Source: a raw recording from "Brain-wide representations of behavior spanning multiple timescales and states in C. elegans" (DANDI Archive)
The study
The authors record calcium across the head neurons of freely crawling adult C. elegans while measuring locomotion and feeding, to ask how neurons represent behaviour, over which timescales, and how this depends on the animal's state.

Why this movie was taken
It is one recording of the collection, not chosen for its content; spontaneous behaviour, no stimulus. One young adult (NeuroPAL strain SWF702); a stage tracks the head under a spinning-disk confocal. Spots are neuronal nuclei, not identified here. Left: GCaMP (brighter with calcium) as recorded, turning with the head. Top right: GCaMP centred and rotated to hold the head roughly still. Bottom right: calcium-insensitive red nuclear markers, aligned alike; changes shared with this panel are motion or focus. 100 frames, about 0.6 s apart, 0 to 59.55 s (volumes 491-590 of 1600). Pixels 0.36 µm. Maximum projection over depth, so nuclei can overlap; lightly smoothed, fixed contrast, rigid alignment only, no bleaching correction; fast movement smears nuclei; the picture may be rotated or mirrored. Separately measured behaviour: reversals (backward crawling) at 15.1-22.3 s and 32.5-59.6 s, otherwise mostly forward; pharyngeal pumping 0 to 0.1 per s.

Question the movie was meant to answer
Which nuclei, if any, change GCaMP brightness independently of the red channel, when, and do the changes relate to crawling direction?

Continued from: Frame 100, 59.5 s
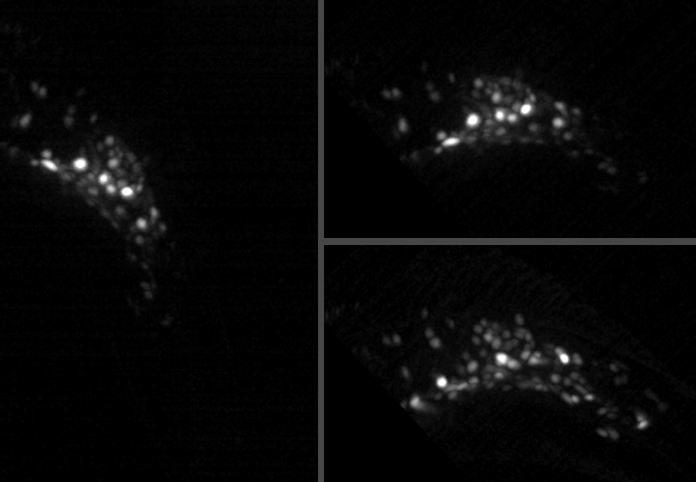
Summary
Head neurons of the crawling worm set travel direction while motor circuits bend the neck. In other work, AVA, AIB and RIM are active in reversals and AVB, RIB and AIY in forward runs [PMC8570696]. Here the worm crawled forward to 15.1 s, reversed to 22.3 s, went forward to 32.5 s and then reversed to the end. Its neck swung throughout; both channels shared the regrouping of nuclei, so that part was bending and roll.

Two nuclei beside one strong mid-ganglion red nucleus changed in opposite directions. One, about 9 µm away on the side opposite the ventral file, dominated at the start, faded from about 11-12 s to a quarter or less by 17.4 s, recovered from about 24 s to near its opening level at 31.9 s, and fell again by 36 s. The other, about 9 µm noseward, brightened at 18.6-21.7 s, stayed high until about 28 s, rose again from about 34 s and remained at the display ceiling to 59.5 s. Two posterior nuclei joined by 38.5 s.

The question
Yes, for at least two nuclei. The first is a strong forward candidate: its GCaMP falls around both reversals and recovers between them, while faint red at its place changes much less. Bleaching cannot explain the recovery. The second is a strong reversal candidate: it rises a few seconds into both reversals, through opposite bends, without matching red, and outlasts the first.

The posterior pair and a signal overlapping the mid-ganglion red landmark rise only in the long reversal. The pair's region was in focus earlier with ordinary GCaMP, so constant expression is unlikely, but its onset falls in a blurred stretch; the landmark's own red is clipped. With two reversals, roll, overlap and no identities, direction coding is supported but not proved.

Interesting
1. The forward and reversal candidates trade places over seconds, not at the instant of the switch. The forward cell starts falling about 3 s before the first reversal, as the worm slows, and takes about 9 s to recover; the reversal cell decays over much the same period. They may belong to opposed circuits, as when RIM tyramine inhibits AVB [PMC8570696], although slow nuclear calcium could add lag. In another worm of this dataset, a ventral pair also rises in reversals and fades slowly afterwards with steady red. Fairly sure of the changes, less of the cause. Test: identify the cells by NeuroPAL, align red-corrected traces to many starts and ends, and silence each.

2. The posterior pair stands out by about 6 s into the long reversal but not during the first, 7 s one, and the landmark signal keeps building to about 50 s. More cells may be recruited as a reversal persists, perhaps to sustain it. Moderate confidence for the pair, low for the landmark. Test: compare tracked activity in short and long reversals, and inhibit the cells mid-reversal.

3. Two GCaMP nuclei flank the strong red nucleus nearer the nose. The file-side one, faint at first, is bright from late in the first reversal and weakens when the neck bends away at 38.5 and 57.1-57.7 s; the overlapping one is weak in the long reversal. The first could be a head motor or proprioceptive signal, but roll and overlap are as likely. Low confidence. Test: segment nuclei in 3D, correlate with neck curvature, and image a GFP control.

